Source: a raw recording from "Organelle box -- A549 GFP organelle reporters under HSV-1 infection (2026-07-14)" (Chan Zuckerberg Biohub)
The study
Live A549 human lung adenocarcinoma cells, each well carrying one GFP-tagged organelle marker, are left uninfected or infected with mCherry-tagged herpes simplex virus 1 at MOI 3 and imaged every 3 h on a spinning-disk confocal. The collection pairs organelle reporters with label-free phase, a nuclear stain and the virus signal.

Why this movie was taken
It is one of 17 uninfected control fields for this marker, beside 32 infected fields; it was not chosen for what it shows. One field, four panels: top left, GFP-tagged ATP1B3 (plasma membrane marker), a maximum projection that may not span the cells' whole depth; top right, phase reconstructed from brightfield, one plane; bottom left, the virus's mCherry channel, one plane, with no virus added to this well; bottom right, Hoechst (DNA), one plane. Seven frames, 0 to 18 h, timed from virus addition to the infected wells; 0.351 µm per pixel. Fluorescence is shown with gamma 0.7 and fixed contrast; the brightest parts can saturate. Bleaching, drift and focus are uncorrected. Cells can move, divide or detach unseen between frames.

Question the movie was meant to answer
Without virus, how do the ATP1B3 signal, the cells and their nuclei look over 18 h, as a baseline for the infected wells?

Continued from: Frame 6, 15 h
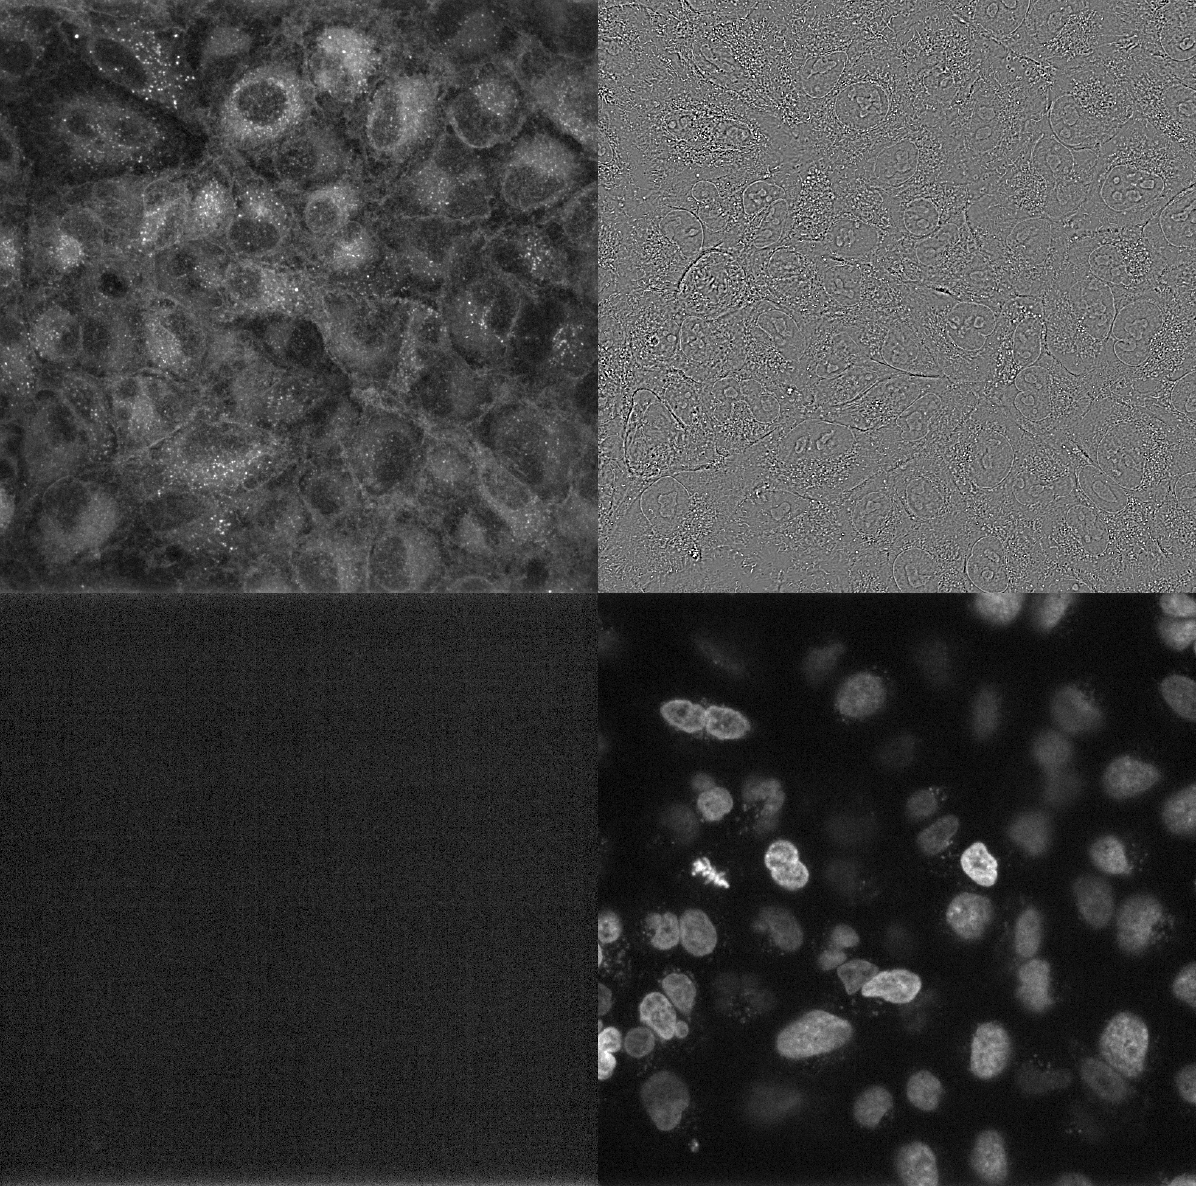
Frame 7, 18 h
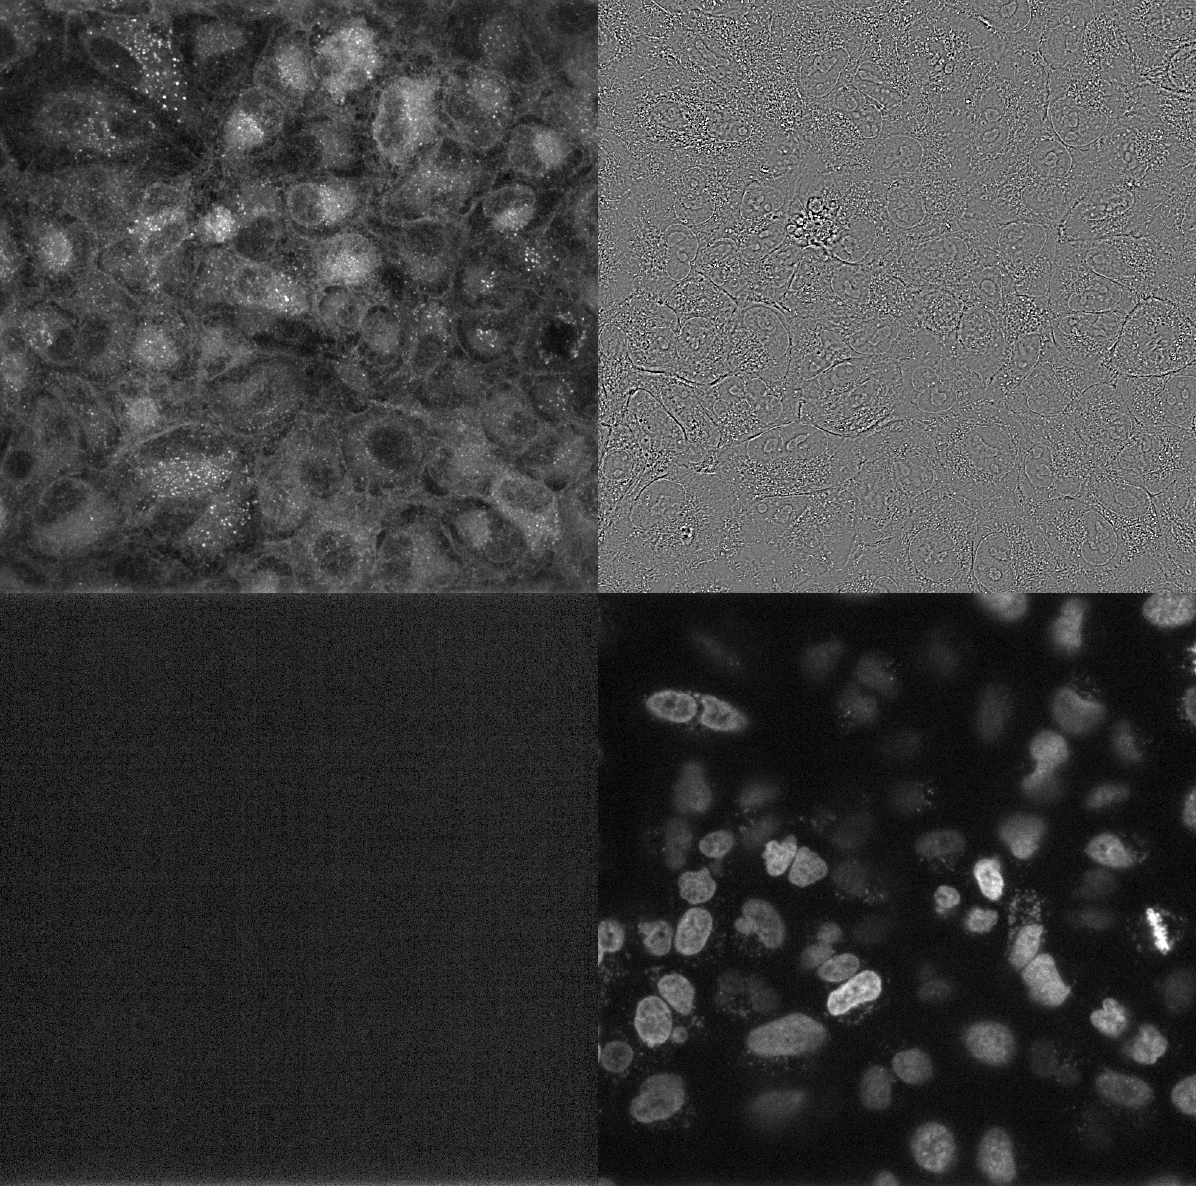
The uninfected sheet is still dividing at 18 h, with at least two cells in mitosis, and one cell may be dying. Toward the right, a cell whose nucleus was a large interphase oval at 15 h has reached metaphase: its chromosomes form a straight, intense plate, the cell has rounded, and ATP1B3 puncta lie around a dark spindle region. Above it, at the field's edge, a second rounded cell trails probable retraction fibres and shows ragged, bright chromosomes, fitting prometaphase or metaphase, though most of it is out of view.

Three other single nuclei have probably been replaced by pairs of smaller ones. Two of these pairs are compact and lobed, as expected when nuclei re-form after mitosis. The earlier metaphase cell has also left mitosis: its bar and rounded body are gone, and small nearby nuclei are probably its daughters.

In the upper centre-left, a flat granular area has contracted into a cluster of bleb-like vesicles with compact ATP1B3 signal. Apoptosis and extrusion could do this, but no nucleus was visible in that area at 12 or 15 h, neighbouring nuclei persist, and only scattered DNA specks lie there now. A dying cell with its nucleus out of plane, a shed cell fragment or settled debris all remain possible.

Elsewhere ATP1B3 still marks contacts and puncta, and the virus channel stays at background. The baseline therefore includes frequent mitosis and perhaps occasional death.

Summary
ATP1B3 is a β subunit of the sodium-potassium pump; in other work β subunits chaperone the catalytic subunit to the plasma membrane, where the pump maintains ion gradients (PMC8192048). At 0 h, ATP1B3-GFP outlined many A549 cell contacts, covered free margins and marked internal puncta. Cells then spread into the open spaces (about 7% of the field at 0 h, 2% at 3 h), and the sheet was essentially closed by 6 h, mainly through movement and spreading.

Closure did not stop the cell cycle. One cell was in anaphase at 3 h, and its probable daughters were in interphase by 6 h. Other cells were in late prophase to prometaphase at 9 h, prophase at 12 h, late prometaphase or metaphase at 15 h, and at least two were in mitosis at 18 h. Several nuclei were replaced by smaller pairs, and the sheet became more crowded. ATP1B3 outlines faded mostly early: their contrast fell about 40% by 6 h and about 50% by 15 h. Strong puncta roughly halved by 6 h, then held steady. One granular area became a bleb-like cluster between 15 and 18 h, a possible death. The virus channel stayed at background.

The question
The movie answers this clearly for general appearance, but only partly for ATP1B3. Uninfected cells stay in a living, mostly flat sheet, close their gaps (0 to 6 h), and retain mostly oval interphase nuclei with nucleoli. In one infected field of another well, cells instead retracted and gaps widened as virus signal rose. Condensed chromosomes from 3 h onward (probably also at 0 h), and a lobed bright DNA mass that had left view by 18 h, show that bright or fragmented DNA alone cannot indicate infection. ATP1B3 is not constant: its early fading also appears in two other uninfected fields, one in another well, and in that infected field before virus signal is obvious, so losses in infected wells need time-matched controls. Bleaching, focus and limited projection depth prevent calling this protein loss. One field cannot give reliable division or death rates.

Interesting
1. Contact signal fades faster than whole-cell ATP1B3, which fell only about 28% by 18 h. Equal bleaching everywhere would not readily change this balance, so endocytosis, slower delivery, focus or altered cell height could contribute. The relative loss at contacts is not consistent in two other uninfected fields, although ATP1B3 around nuclei rises relative to the rest in both. Confidence is moderate for this field, low for generality or cause. Surface biotinylation, or antibody labelling of unpermeabilised cells, with full-depth stacks at several densities would test it.

2. The large upper-left cell appears to hold two touching nuclei at every time from 0 to 18 h without entering visible mitosis. Failed cytokinesis or fusion could have made it binucleate, and it may be arrested. Confidence is fairly high for two nuclei, low for origin or arrest. A membrane stain, longer tracking and p21 or FUCCI reporters would help.

3. Clusters of tiny Hoechst-stained dots lie beside many interphase nuclei, here and in another uninfected well. Their number and size suggest dye in lysosomes more than micronuclei, though mitochondrial DNA or mycoplasma is possible. Confidence in this identity is low. LysoTracker, lamin B1 and TFAM labelling, plus mycoplasma PCR, would separate these.

